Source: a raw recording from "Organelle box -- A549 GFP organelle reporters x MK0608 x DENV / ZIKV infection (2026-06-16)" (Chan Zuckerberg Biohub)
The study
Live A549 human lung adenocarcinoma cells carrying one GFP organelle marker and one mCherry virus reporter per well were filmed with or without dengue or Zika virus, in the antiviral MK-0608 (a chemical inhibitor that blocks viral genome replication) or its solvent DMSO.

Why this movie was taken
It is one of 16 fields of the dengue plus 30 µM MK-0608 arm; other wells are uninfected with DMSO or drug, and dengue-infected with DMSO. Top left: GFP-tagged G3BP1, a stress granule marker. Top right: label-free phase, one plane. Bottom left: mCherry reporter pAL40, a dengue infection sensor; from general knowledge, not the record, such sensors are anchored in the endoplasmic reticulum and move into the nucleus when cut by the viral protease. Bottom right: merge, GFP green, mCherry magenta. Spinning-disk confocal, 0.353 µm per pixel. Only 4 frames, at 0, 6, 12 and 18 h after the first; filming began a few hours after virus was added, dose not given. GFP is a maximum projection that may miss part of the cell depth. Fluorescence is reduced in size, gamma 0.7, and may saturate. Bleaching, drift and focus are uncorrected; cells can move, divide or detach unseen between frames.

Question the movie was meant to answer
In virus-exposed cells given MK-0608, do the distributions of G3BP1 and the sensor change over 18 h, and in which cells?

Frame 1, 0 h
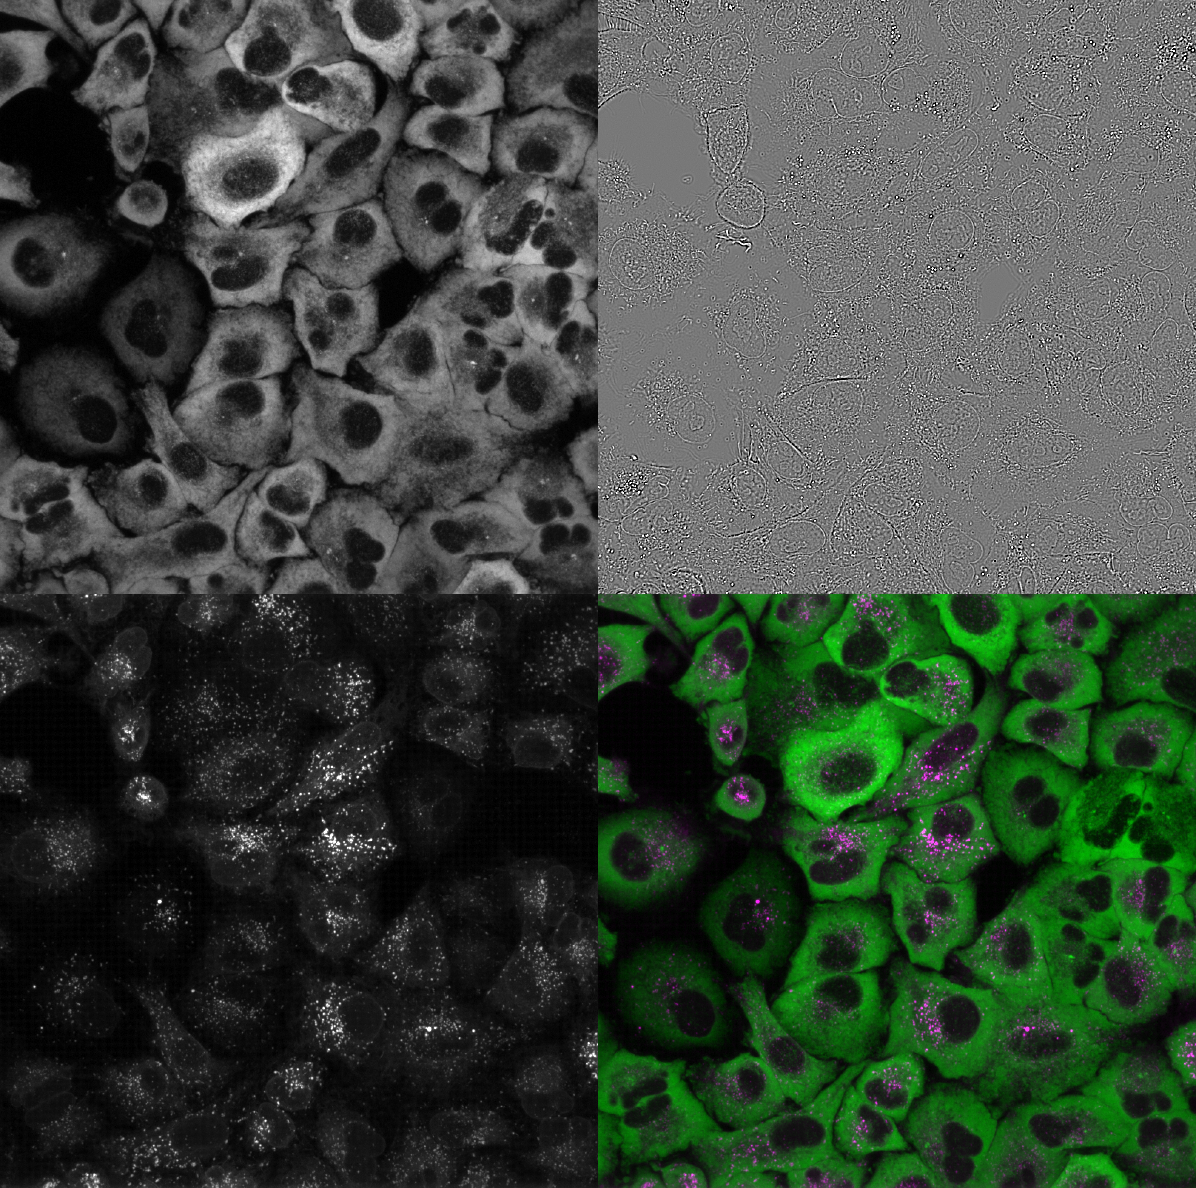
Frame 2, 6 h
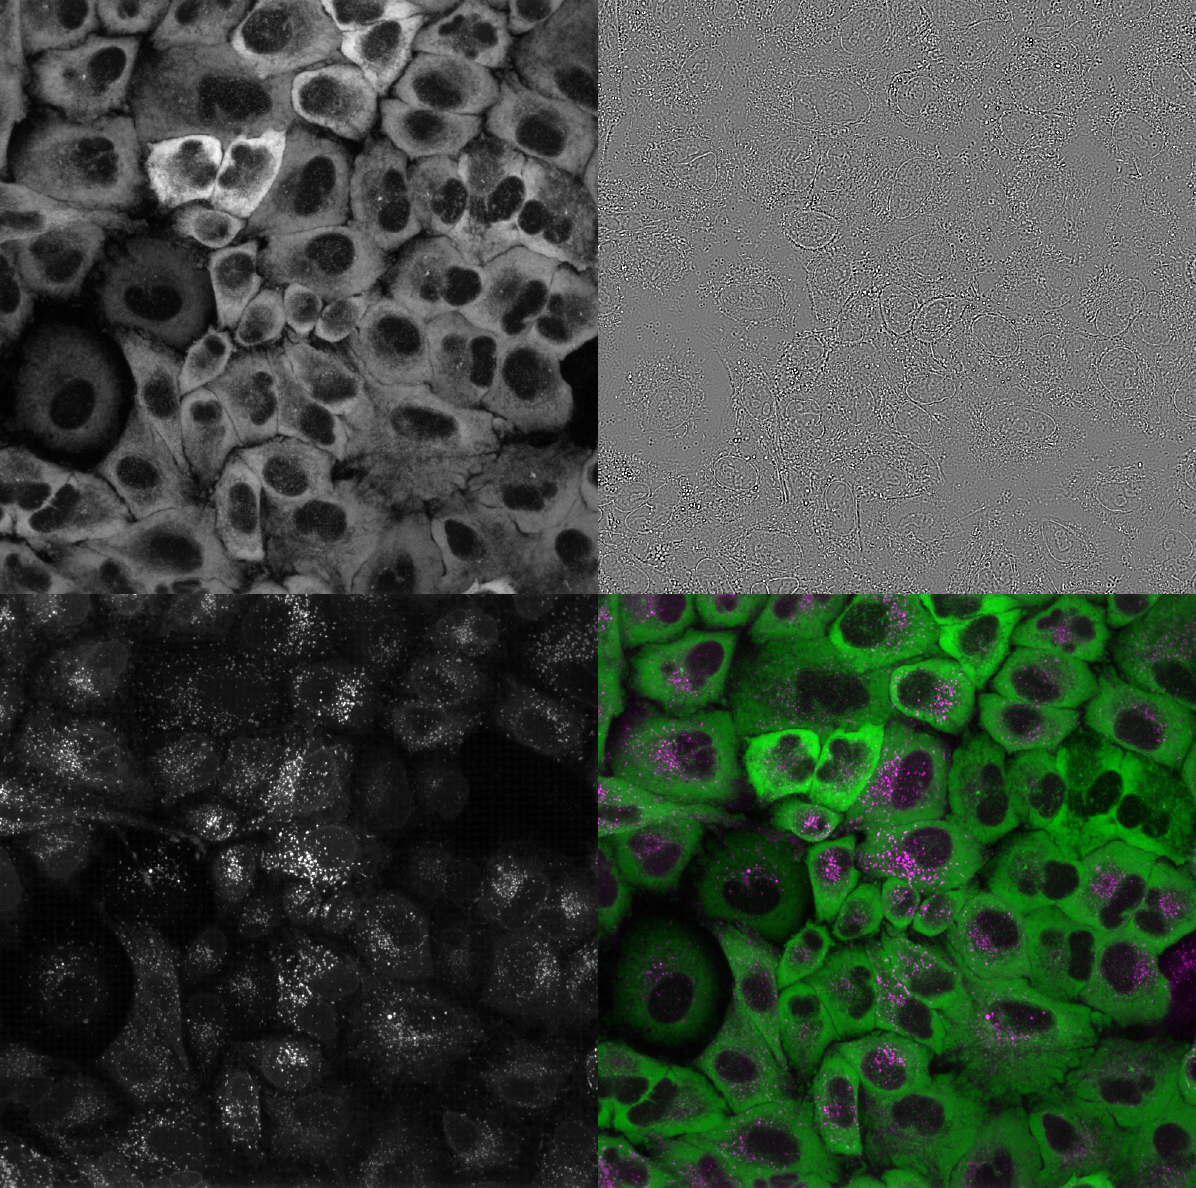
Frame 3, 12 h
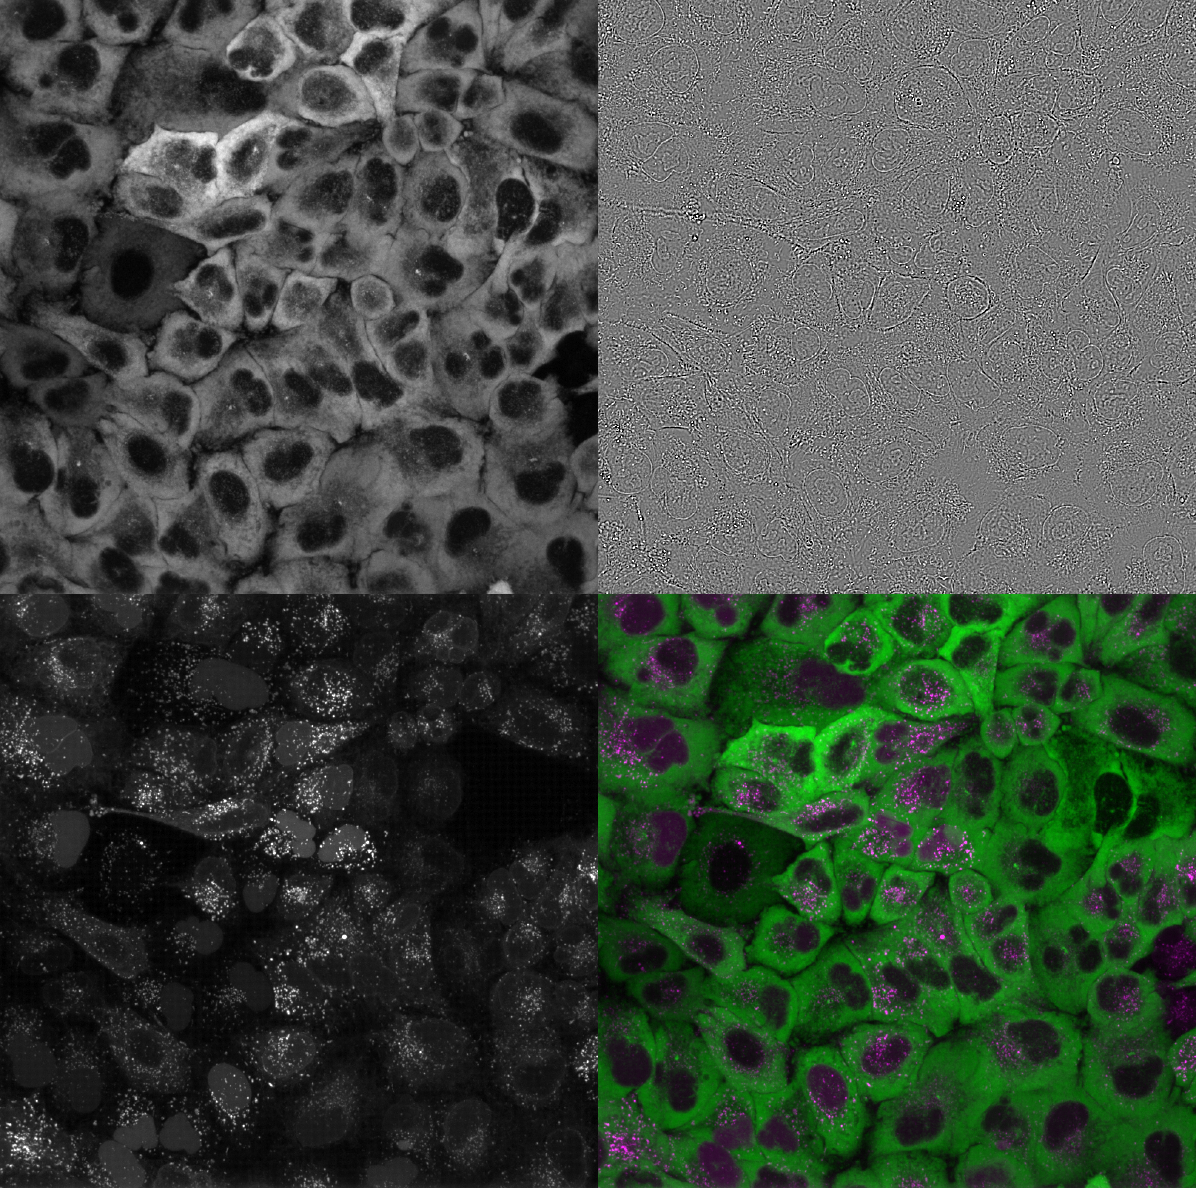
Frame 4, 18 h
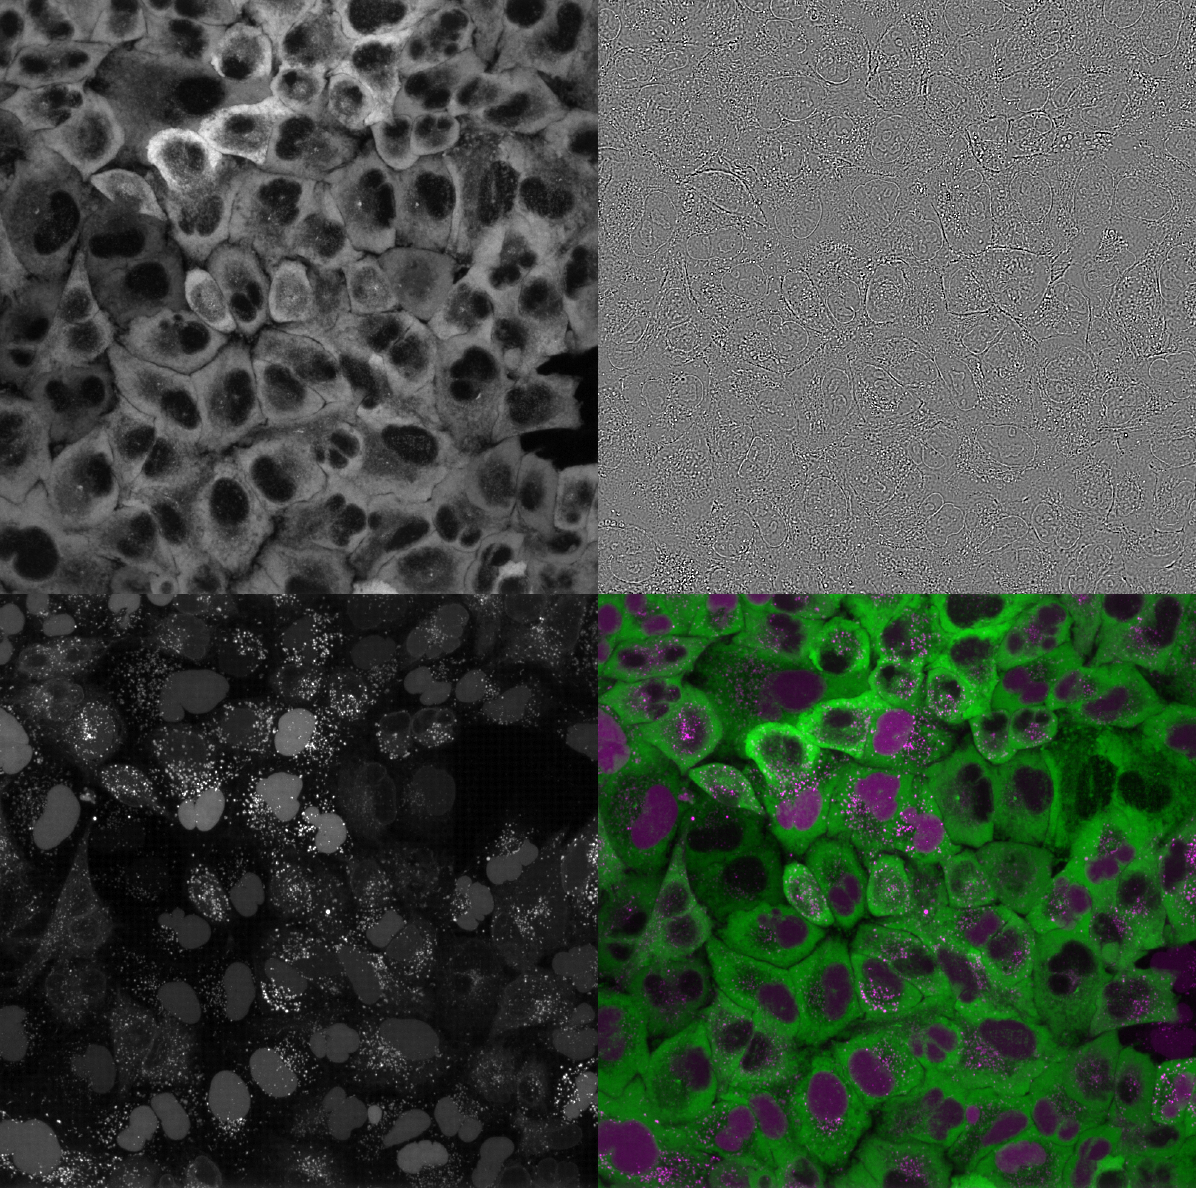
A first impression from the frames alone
Viral protease activity is detectable despite a polymerase inhibitor: incoming-genome translation or drug escape?. Nuclei go from dark to filled, and the tracked dim-G3BP1 cell brightens again by 18 h, which uninfected cells with the same drug do not show. Protease must therefore be made. Incoming genomes could supply a little protease that a stable nuclear fragment integrates over many hours, so the reporter would read protein made without genome copying. Residual replication at 30 µM is the equal alternative, and the movie cannot separate them. The distinction matters for using this sensor to score replication inhibitors.

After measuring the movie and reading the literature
Antiviral delays dengue's protease signal without abolishing it
In one well of dengue-infected lung cells given a drug that blocks viral genome copying, the sensor for the viral protein-cutting enzyme still filled 57 of 109 scored nuclei by the last frame, roughly six hours or more later than without drug, which fits a virus that is slowed rather than stopped, although the cause was not tested.

What this movie cannot show should come first: no viral RNA, drug dose series, protease inhibitor or replication-dead virus was filmed, and the time of drug addition is unrecorded. Where the protease comes from is therefore inference.

Cells carrying a dengue-protease sensor were infected and given MK-0608, a nucleoside inhibitor of the viral polymerase. The first reader saw nuclei fill despite the drug, and offered incoming-genome translation and drug escape as equal explanations.

The filling is real. Early on the sensor is cytoplasmic; by 18 h many nuclei are evenly filled. The dim-G3BP1 cell goes 0.014, 0.023, 0.066, 0.095, and 5 of 5 matched filled nuclei brighten from 12 to 18 h. In two fields of one well, filled nuclei rise 0/79, 3/107, 21/119, 57/109; in uninfected cells with drug they end at 2/48, with DMSO at 1/66. Saturation is negligible. Only GFP is stated to be a maximum projection; the mCherry plane handling is not stated. Projection could overlay cytoplasm on nuclei and set their baseline, but would do so in uninfected cells too. No averaging or excerpting is involved, as all four frames were used.

The missing comparison was infected DMSO: 13/102 filled at 6 h and 88/97 at 12 h. The drug arm runs about 6 h or more late and, at the lagged time, weaker: nuclear/cytoplasmic ratio 4.3 against 16, and only about half the cytoplasmic signal lost. So the drug acts, delaying and weakening the response, without holding it down for the whole film.

This favours slowed replication, about 70%. Incoming genomes are present from the start, yet the drug arm is at background at 6 h and rises steeply from 12 to 18 h, usually faster than constant-rate protease synthesis predicts. That test is not decisive: slower growth fits 11% of resamples under one timing assumption and 20% in the main movie alone, and a translation lag would mimic it. Partial cytoplasmic loss also suits a weak protease of any origin. A stated EC50 of 5-15 µM for this compound on flaviviruses makes escape at 30 µM unsurprising, though from other cells and assays. Copying before the drug acted (12%) and incoming-genome translation alone (12%) stay open.

None of this is in the record, which has no paper. The nearest work opened, FlavER, shows dengue-dependent nuclear translocation from about 8 h after infection; MK-0608 is known to inhibit dengue in A549. What is left as new is a delayed, weaker sensor response under a polymerase inhibitor, an ordinary extension in one well per arm. Practical inference: score onset time as well as endpoint. A dose series with negative-strand RNA and a replication-dead genome would decide.

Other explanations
1. Incoming-genome translation alone: about 12%. For: genomes are translated before copying and a nuclear fluorescent fragment integrates; cytoplasmic loss in filled drug cells is only partial; the single tracked cell fits a time-squared rise. Against: the drug arm is at background at 6 h (3/107) and most filling comes at 12-18 h; growth is usually steeper than time squared. An electroporated Zika luciferase RNA elsewhere gave a control signal that began to fall after about 6 h (analogy only).
2. Some copying before the drug acted (late addition or slow activation), then translation of those genomes: about 12%. Timing not recorded; not separable here.
3. Drug loss, resistant virus or secondary spread: about 5%. Eighteen hours is short for resistance; drug decay not tested.
4. Toxicity, division, focus, projection or display artefact: about 1%. Uninfected + drug 2/48 filled at 18 h; filled nuclei are sharply bounded.

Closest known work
Nearest: PMC9640912 (opened), FlavER, an ER-anchored dengue-protease reporter. Same: live nuclear translocation in infected and not mock cells, from about 8 h post infection, half-maximal near 14 h; use in antiviral screens proposed. Differs: U2OS cells, roughly linear rise, and no replication inhibitor in the passages read. Left as new: only the delayed, weaker sensor response under a polymerase inhibitor.
PMC12928577 (opened): MK-0608 active against DENV2 in A549 at 24 h by envelope antigen. Differs: fixed endpoint, no protease sensor.
PMC4862633 (opened): 7DMA (=MK-0608) against Zika; antigen fully blocked only above lower doses that left it present; EC50 5-15 µM across flaviviruses. Differs: Zika, Vero cells, no live sensor.
PMC7229856 (opened): translation of introduced Zika reporter RNA. Differs: electroporated RNA.
PMC5697845 (not opened; abstract opening seen): dengue protease sensor using nuclear Cre.

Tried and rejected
Two segmentations were rejected: one found too few, oversized nuclei, the other counted cell junctions. The third required a wide dark G3BP1 basin, was checked by overlay and limited to reporter-positive seeds. It detects the visible positive case (88/97 in DMSO at 12 h); uninfected arms give 0-7% at >3.5 but up to 6/48 at >3. My earlier wording that filled drug-arm cells lose most cytoplasmic sensor was withdrawn: the measured loss is about half. The growth-exponent test was run to separate constant-template translation from replication; it leans to replication but is not decisive. Searches for dengue translation without replication and for inhibitor kinetics on such sensors found no direct match.

